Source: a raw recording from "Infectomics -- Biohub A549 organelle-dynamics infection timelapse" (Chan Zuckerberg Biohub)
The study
Live A549 human lung adenocarcinoma cells carrying a fluorescent organelle reporter were filmed on Mantis, a label-free and light-sheet microscope, to follow organelles over time with and without flavivirus infection. With this marker the record lists uninfected fields and dengue virus fields (MOI 5).

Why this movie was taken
It is one of 12 uninfected control fields, from well A4, with no virus or vehicle added. Top panel: fluorescence; green is TOMM20 (mitochondria), magenta is the mCherry viral infection sensor. From general knowledge, not the record, such sensors are anchored in the endoplasmic reticulum and move into the nucleus once the viral protease cuts them. Bottom panel: label-free phase of the same field, one plane. Scale 0.168 µm per pixel. There are 32 frames, 24.9 min apart, from 5 h to 17.88 h after the plate's other wells were infected. Frames 24 and 27 are empty and black. Fluorescence is a projection that may not span the whole cell depth, shown at gamma 0.7 with fixed contrast; the brightest parts can saturate. Bleaching, drift and focus are uncorrected. Other fields of this well may overlap. Nobody chose the recording for what it shows; it may be uneventful.

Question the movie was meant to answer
Without virus, how do the mitochondria, the sensor signal and the cells' shape and position behave over about 13 h, as a baseline for infected wells?

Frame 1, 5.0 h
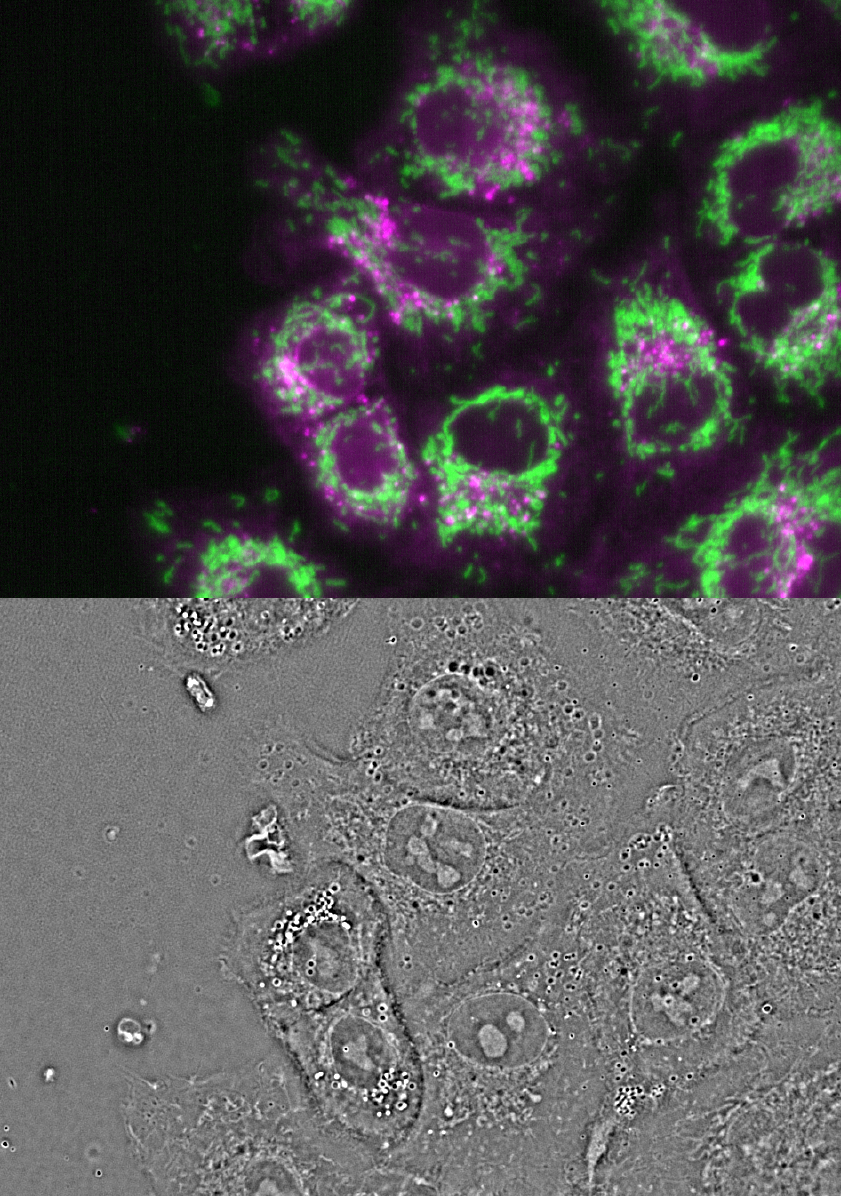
These A549 cells are an epithelial-type lung cancer line growing as a flat patch, here with a free margin facing bare substrate. TOMM20, a receptor of the outer-membrane import machinery, outlines their mitochondria, which elsewhere are known to travel on microtubules and to remodel continually by fusion and fission. The mCherry sensor should stay out of the nucleus unless a viral protease cuts it. With no virus here, the movie tests how much mitochondrial remodelling, sensor redistribution and cell movement happen anyway.

At 5 h the cells look healthy and interphase: they are spread, with intact nuclear outlines and prominent nucleoli in phase. Mitochondria crowd around the nucleus as dense short tubules, often massed on one side, with only scattered short ones in the thin periphery; the few threads crossing nuclei probably lie above or below them in the projection. The sensor is faint through the cytoplasm, traces a thin rim around many nuclei, as an endoplasmic reticulum anchor would predict, and concentrates in juxtanuclear puncta. The puncta are perhaps lysosomes, where mCherry stays fluorescent (PMC3931630). Most nuclei are dim, but those of a cell near the margin and of both cells in a small, compact pair carry two to three times the signal of the dimmest ones, so the uninfected baseline is not zero. Free mCherry can enter nuclei without virus (PMC13399571), and sensor above or below the nucleus also adds to a projection. That pair, pressed together with thick borders, may be recent sisters.

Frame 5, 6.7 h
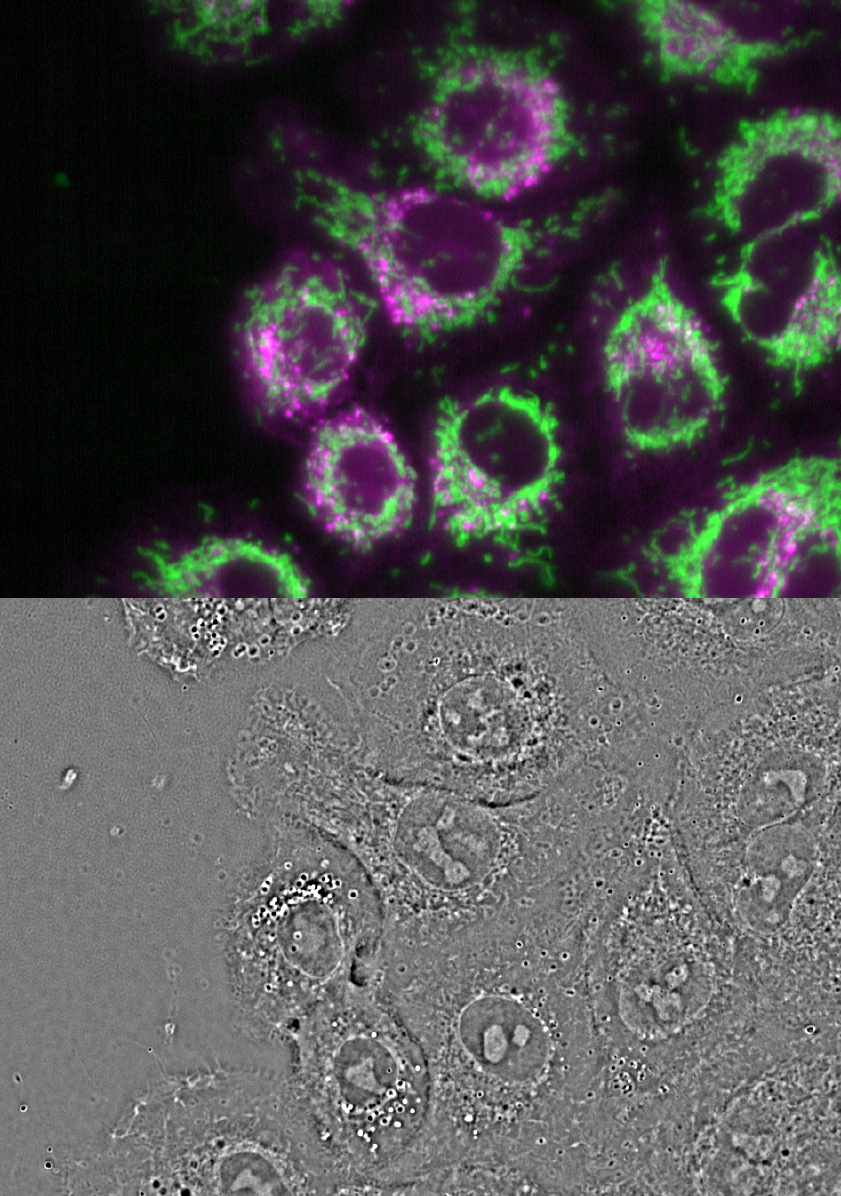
The compact pair is separating and flattening: their nuclei move from about 18 to 25 µm apart, the contact between them narrows beside an opening notch, and the upper cell spreads a thin sheet toward the bare substrate. That fits sisters respreading after division, though ordinary migration could do the same. Above them, the margin cell's leading edge becomes a broader, ruffled lamella, probably driven by actin assembly, while its nucleus stays nearly in place. Short mitochondria already lie scattered in this lamella, as they did at its base and front at 5.0 h.

Mitochondria keep rearranging without an overall shift to fragments or to a network. The cell inside the patch draws its mitochondria into a tapered tip, and short tubules turn up in new peripheral positions from frame to frame. Peripheral mitochondria seem to vanish at 6.2 h but are back at 6.7 h, so this is a change of focus, not retraction.

Sensor puncta redistribute around some nuclei, extending farther around the uppermost large cell's. Nuclear haze persists in the margin cell and in both cells of the pair but falls slightly rather than rising, which gives no sign of protease-like activation.

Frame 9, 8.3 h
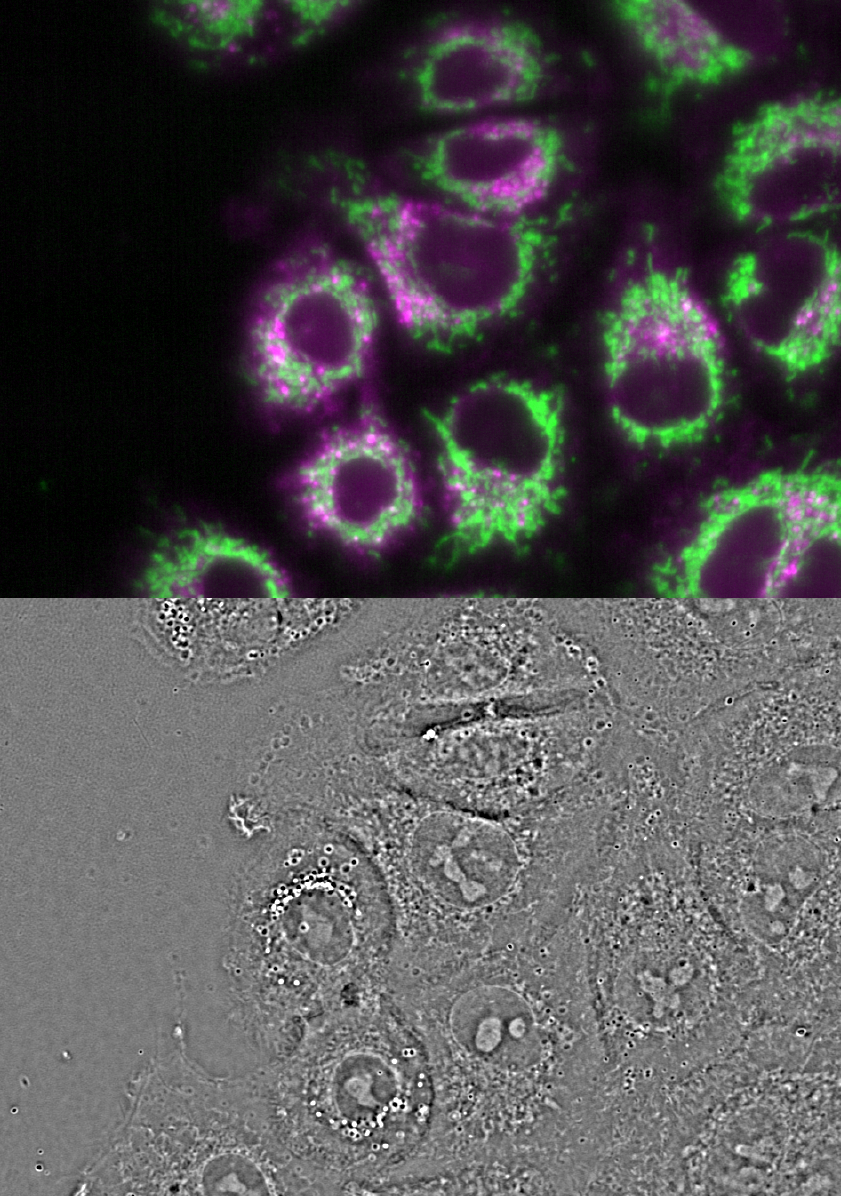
The uppermost large cell divides. At 7.1 h it is still flat, but its nucleoli have blurred and its mitochondria have drawn into a ring around the nucleus, suggesting prophase. By 7.5 h it has rounded up, tethered by radiating retraction fibres, with mitochondria scattered through the body as short pieces and the nuclear outline gone. A small central gap free of mitochondria and sensor may be the chromosome plate. In other cells, Cdk1-driven Drp1 fission fragments mitochondria at mitosis (reviewed in PMC8595210), which may explain the pieces, though little of the tall rounded cell may be in focus. By 7.9 h two daughters face each other across a new cleft with a refractile spot, possibly the midbody, so flat mother to cleaved daughters took about 50 min. By 8.3 h they are spreading, with mitochondria ringing oval nuclei. The margin cell next to them has been pushed aside, its nucleus displaced 4 to 5 µm away from the bare substrate.

Both daughters inherit mitochondria in similar amounts, but the sensor puncta, massed on one side of the rounded mother, go mostly to the lower daughter, which carries nearly twice the sensor. Mitosis thus creates unequal sensor signal without virus. Both daughters' nuclei carry mild haze.

Neighbours stay in interphase; one gathers its mitochondria more heavily on one side of its nucleus.

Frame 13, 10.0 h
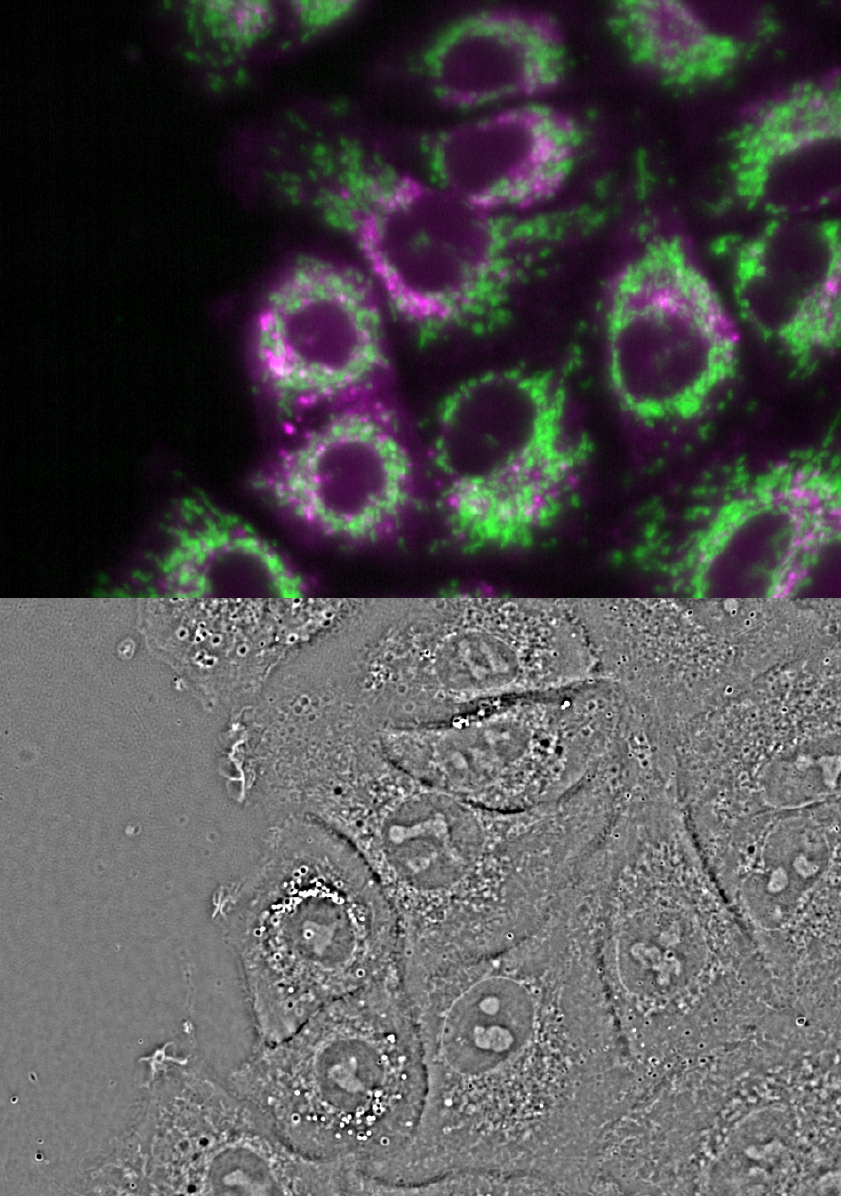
The margin cell repositions after its neighbour's division. Its nucleus, pushed inward by 8.3 h, returns about 5 µm toward the bare substrate by 10.0 h, which brings it back close to where it lay at 6.7 h rather than advancing it. Its nucleoli also change orientation sharply between 9.6 and 10.0 h, so the nucleus has probably turned. Mitochondria have been scattered in its lamella all along; what changes from 8.7 h is that they mass densely at the lamella's base, ahead of the nucleus, while others trail out behind and sensor puncta stay along its flank. Microtubule transport probably carries the mitochondria, and release of the neighbour's pressure may let the nucleus recentre. The tapered cell inside the patch truly advances, its nucleus, mitochondria and juxtanuclear sensor focus moving together by about 6 µm.

The compact pair reverses course. Their nuclei, 29 µm apart at 8.3 h, draw in to about 24 µm, and by 9.6 h the notch has closed into a straight contact. The lower cell's tight mitochondrial ring loosens.

The new daughters flatten as the cleft narrows to a border and distinct nucleoli return, consistent with G1. The lower daughter still carries more sensor.

Mitochondria look more thread-like at 8.7 h only, probably because of focus. No nucleus shows a sustained rise in sensor.

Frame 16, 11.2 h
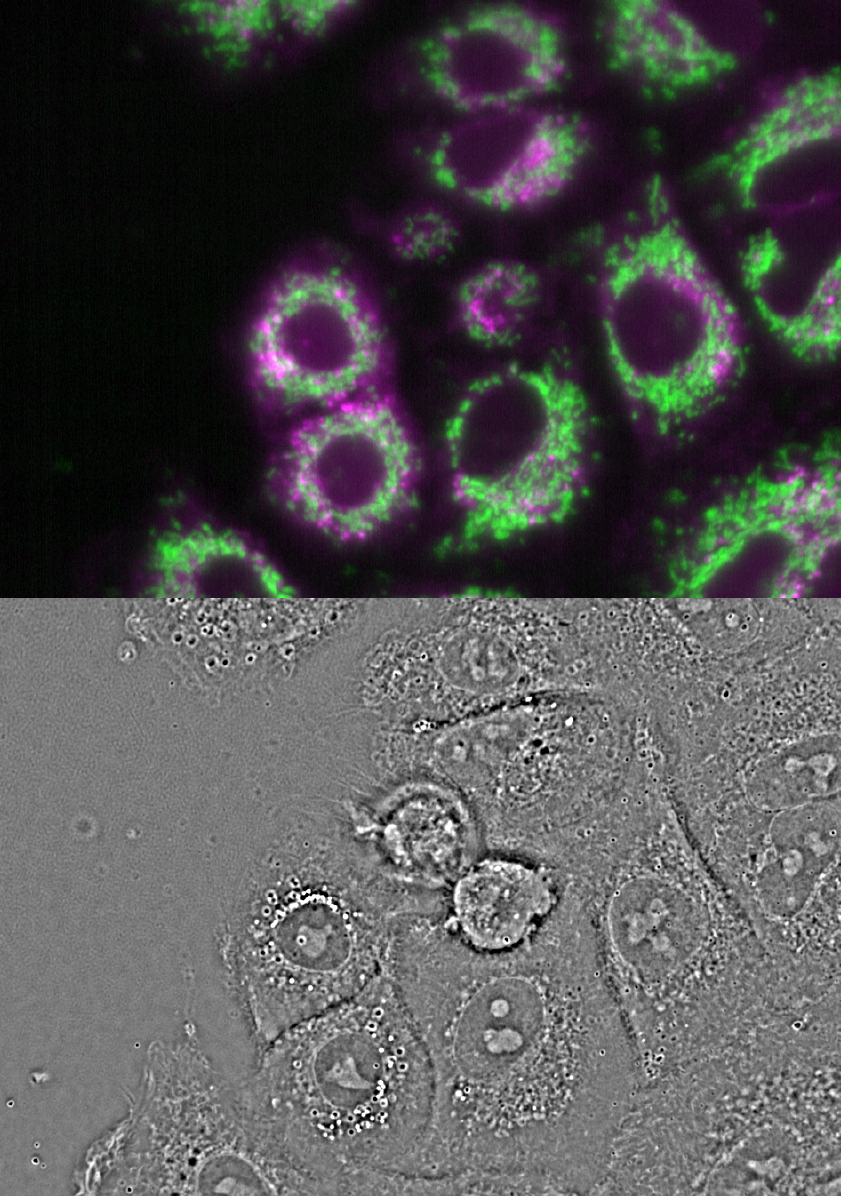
The margin cell divides, the second mitosis in this uninfected field. At 10.4 h its nucleoli lose their sharp outlines and its sensor, massed along one flank at 10.0 h, now lines most of the nucleus, suggesting prophase, although the cell is still flat and mitochondria still fill its lamella. By 10.8 h it has abandoned that lamella and pulled into a steep-edged wedge on long retraction fibres, with short mitochondria and sensor puncta scattered where the nucleus had excluded them, consistent with nuclear envelope breakdown. By 11.2 h two rounded daughters touch, so it went from spread cell to cleavage within about 50 min. Retraction fibres probably preserve anchor points for respreading.

Both daughters contain mitochondria, but the one facing the patch shows more sensor, as in the first division. It also shows more TOMM20, so their different heights probably exaggerate the difference, since the projection may miss part of each tall cell. This nucleus's earlier haze, which had been fading, plainly did not prevent division.

The first division's lower daughter gathers its sensor beside its nucleus, while the lowest margin cell extends a ruffled lamella. Other neighbours keep sensor-poor nuclei and perinuclear mitochondria.

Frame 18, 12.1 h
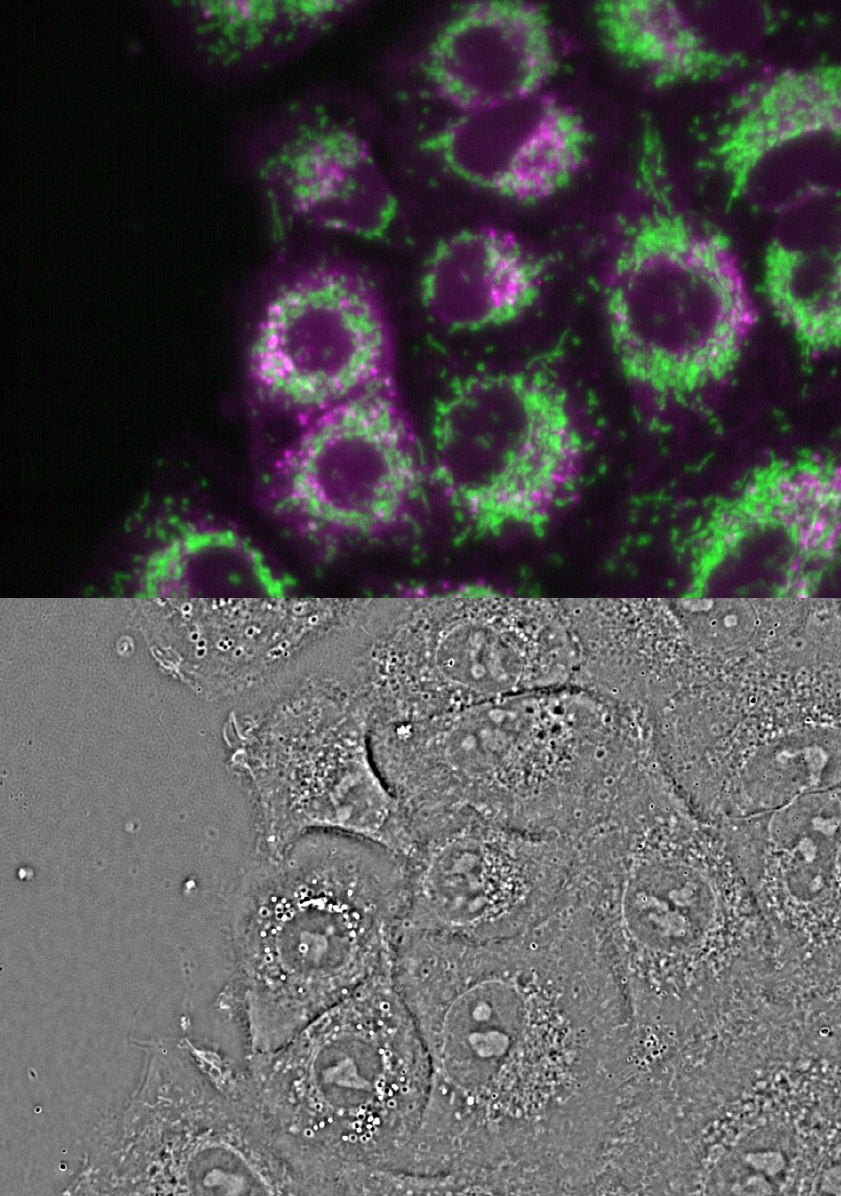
The margin cell's daughters leave mitosis and respread quickly. By 11.6 h both are flat: the outer one has moved more than 10 µm back onto bare substrate, while the inner one fills the gap between its neighbours. Retraction fibres may have guided this. By 12.1 h nucleoli are distinct and mitochondria lie outside clear nuclear areas, consistent with rebuilt nuclear envelopes and early G1.

In each daughter, mitochondria and sensor puncta gather most heavily on the side of the nucleus away from its sister, so the outer cell's lie toward the free margin. The centrosome, left near the former spindle pole, probably draws them there along microtubules. Flattening shrinks the sensor difference between them from about twofold to about 1.5-fold, so cell height explains part of it. The rest persists while their mitochondrial signal is closer to equal, so the inner daughter probably did inherit more sensor-bearing compartments. Both nuclei keep only mild haze.

Neighbours remain in interphase. Their longer peripheral mitochondria and the pieces over nuclei at 12.1 h may reflect a focus shift rather than fusion.

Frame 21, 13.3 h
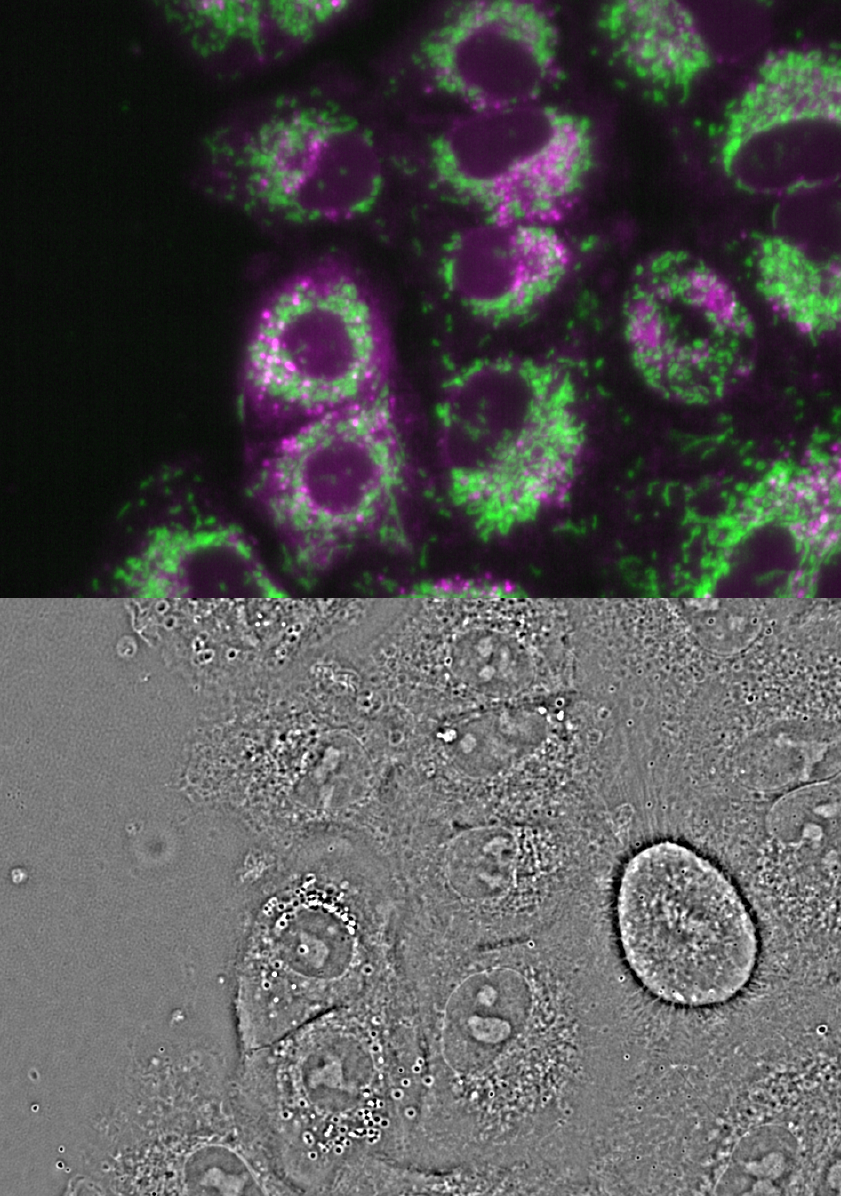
The cell inside the patch with the tapered tip enters mitosis, the third division here. At 12.5 h its nucleoli break up into small pieces, and its mitochondria withdraw from the tip between 12.5 and 12.9 h, while the nuclear outline is still intact, suggesting prophase. By 13.3 h the cell is a steep-edged oval of about 31 by 25 µm fringed by retraction fibres, so rounding took no more than 25 min. Short mitochondria now fill its body, but a narrow central zone excludes them, and the sensor puncta have gathered in two clusters about 13 µm apart flanking that zone. The zone is probably the chromosomes. If the clusters sit at spindle poles, dynein may have drawn the sensor-bearing compartments there, but they lie along the cell's short axis, where a mature spindle would be unusual, so this stays a guess. They are not nuclear sensor accumulation.

The margin cell's outer daughter flattens as its thick borders with its neighbours fade, and pushes a thin lamella several micrometres onto bare substrate. Its sensor collects beside the nucleus on the margin side. Interphase neighbours keep mild nuclear haze, with no sustained rise.

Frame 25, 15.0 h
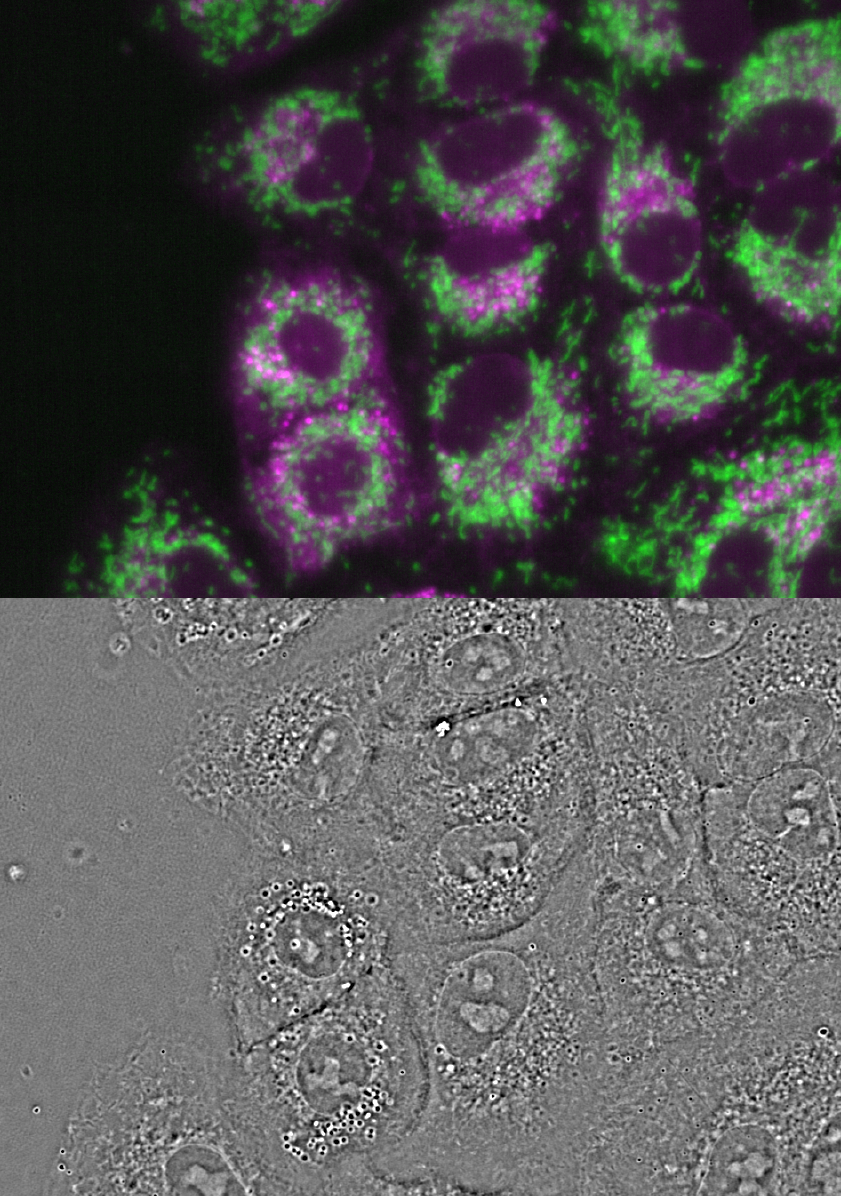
The third dividing cell completes mitosis and its daughters enter early G1. By 13.7 h cytokinesis has left two compact, steep-edged daughters; by 14.1 h they are flat and angular, with mitochondria ringing small nuclei. By 15.0 h the nuclei have enlarged and show nucleoli, probably as chromatin decondenses and import resumes. As after the second division, mitochondria gather mainly on the side away from the sister, and the upper daughter threads some into a tapering extension between neighbours.

The daughters lie nearer the mother's long axis than the line that joined her two sensor clusters, about 65 to 70° away from that line. Either the spindle rotated before anaphase or the clusters did not mark its poles. The two show similar total sensor at 13.7 h, but once flat the upper one carries up to about 1.5 times as much as its sister.

The margin cell's inner daughter shifts its mitochondria and sensor from one flank of its nucleus round to the side away from the first division's lower daughter between 14.1 and 15.0 h, perhaps through centrosome repositioning. No nucleus shows a sustained rise in sensor.

